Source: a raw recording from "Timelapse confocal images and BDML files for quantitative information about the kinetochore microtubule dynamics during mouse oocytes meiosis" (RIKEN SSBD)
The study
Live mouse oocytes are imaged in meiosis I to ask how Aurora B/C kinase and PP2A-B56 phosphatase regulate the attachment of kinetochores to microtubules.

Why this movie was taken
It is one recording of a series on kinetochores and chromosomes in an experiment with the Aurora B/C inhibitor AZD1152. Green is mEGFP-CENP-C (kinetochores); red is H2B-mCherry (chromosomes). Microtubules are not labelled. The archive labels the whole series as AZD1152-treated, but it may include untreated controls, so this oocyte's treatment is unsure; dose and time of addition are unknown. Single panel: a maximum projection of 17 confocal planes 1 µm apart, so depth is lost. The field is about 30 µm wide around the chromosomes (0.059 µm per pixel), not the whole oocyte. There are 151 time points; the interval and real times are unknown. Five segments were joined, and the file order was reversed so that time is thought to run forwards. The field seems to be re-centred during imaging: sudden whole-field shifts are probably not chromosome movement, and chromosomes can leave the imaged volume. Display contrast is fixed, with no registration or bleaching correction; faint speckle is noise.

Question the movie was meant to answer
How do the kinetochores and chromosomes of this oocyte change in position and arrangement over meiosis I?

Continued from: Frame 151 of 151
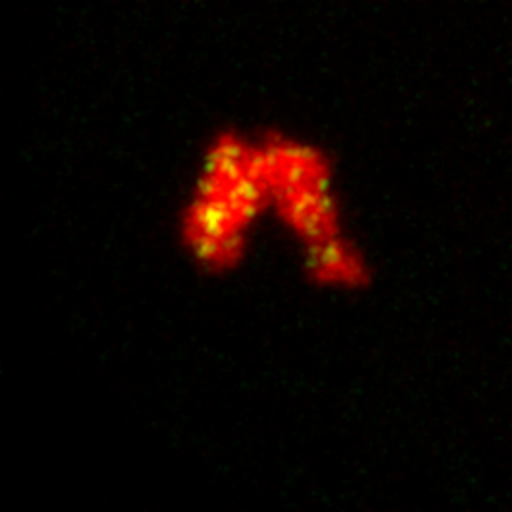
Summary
The oocyte must attach 20 bivalents to a spindle built without centrosomes, so that homologues face opposite poles before arm cohesion is cut. Microtubules are unlabelled, so spindle behaviour is inferred. Real times are unknown.

At frame 1 the chromatin is decondensed and centromeres are probably clustered around the nucleolus. By frame 20 the chromatin has condensed and the clusters have split. By frames 34–53 individual bivalents spread into a loose ring about 18–22 µm wide, many with both kinetochores inward, as if pushed onto a microtubule mass. From frame 59 they form a band with increasingly opposed kinetochores, but alignment is repeatedly lost and regained (frames 67–110).

Between frames 110 and 129 a plate forms, then abruptly stretches, probably anaphase I. At frame 135 two sets lie about 13 µm apart, joined by a bridge containing kinetochores. Faint cytoplasmic fluorescence shows the cell edge bulging around one set, with a waist beside the bridge at 138, as in polar body extrusion. By frame 140 the bulge is sinking back and the sets have drawn together; at frame 151 one condensed, arched mass lies in a rounded cell. Segregation, and probably cytokinesis, fails.

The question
The movie answers this partly. It clearly shows kinetochores moving from clusters (frame 1) to scattered foci (20), an inward-facing ring (34–53), an unstable band with opposed pairs (59–110), a plate that stretches (before and at 129), two bridged sets (135) and a rejoined mass (140–151). About 40 foci in many frames match 20 bivalents. Depth, rotation and departures from the field limit individual tracking, especially near frame 110.

It cannot show whether Aurora B/C inhibition caused the poor alignment or failed separation: treatment is uncertain and attachments are not visible. The three other recordings checked give no clean control: one ends with two sets joined by a long chromatin bridge, one with nearly all chromosomes in a single mass, and one stops before anaphase. PP2A-B56 is not tested. Rates cannot be calculated.

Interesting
1. The separated sets rejoin as a polar-body-like bulge retracts (135–151). Blocking Aurora B/C function in mouse oocytes is known to give such retraction after failed cytokinesis (PMC3937256), so treatment is a good candidate cause; bridging chromosomes could also help recoil. I am confident they rejoin and fairly confident of the bulge, less so of the cause. The sequence shows no visible break there, though real timestamps are missing. Label membrane, midzone and REC8, and compare controls with timed AZD1152 addition.

2. Alignment is lost and then recovered: the array reaches 30 µm by frame 99 and is split in two at 110, yet a plate forms before 129. Attachments may remain changeable, or the spindle itself may be remodelling. Recovery is clear; its cause is uncertain, and tilt exaggerates some changes. Track kinetochores in 3D with labelled microtubules and assay cold-stable attachments.

3. Separation apparently starts with two compact bivalents off the plate (129), at least one with both kinetochores spindle-facing, and perhaps a third outside the field on the opposite side. The checkpoint may be weak, as expected if Aurora B/C is inhibited: blocking both kinases removes BUB1 from kinetochores (PMC3937256). It may instead be satisfied by mono-oriented attachments. I am moderately confident they are unaligned, less so of their attachments. Image MAD2 and securin together, with and without inhibitor, and count chromosomes afterwards.

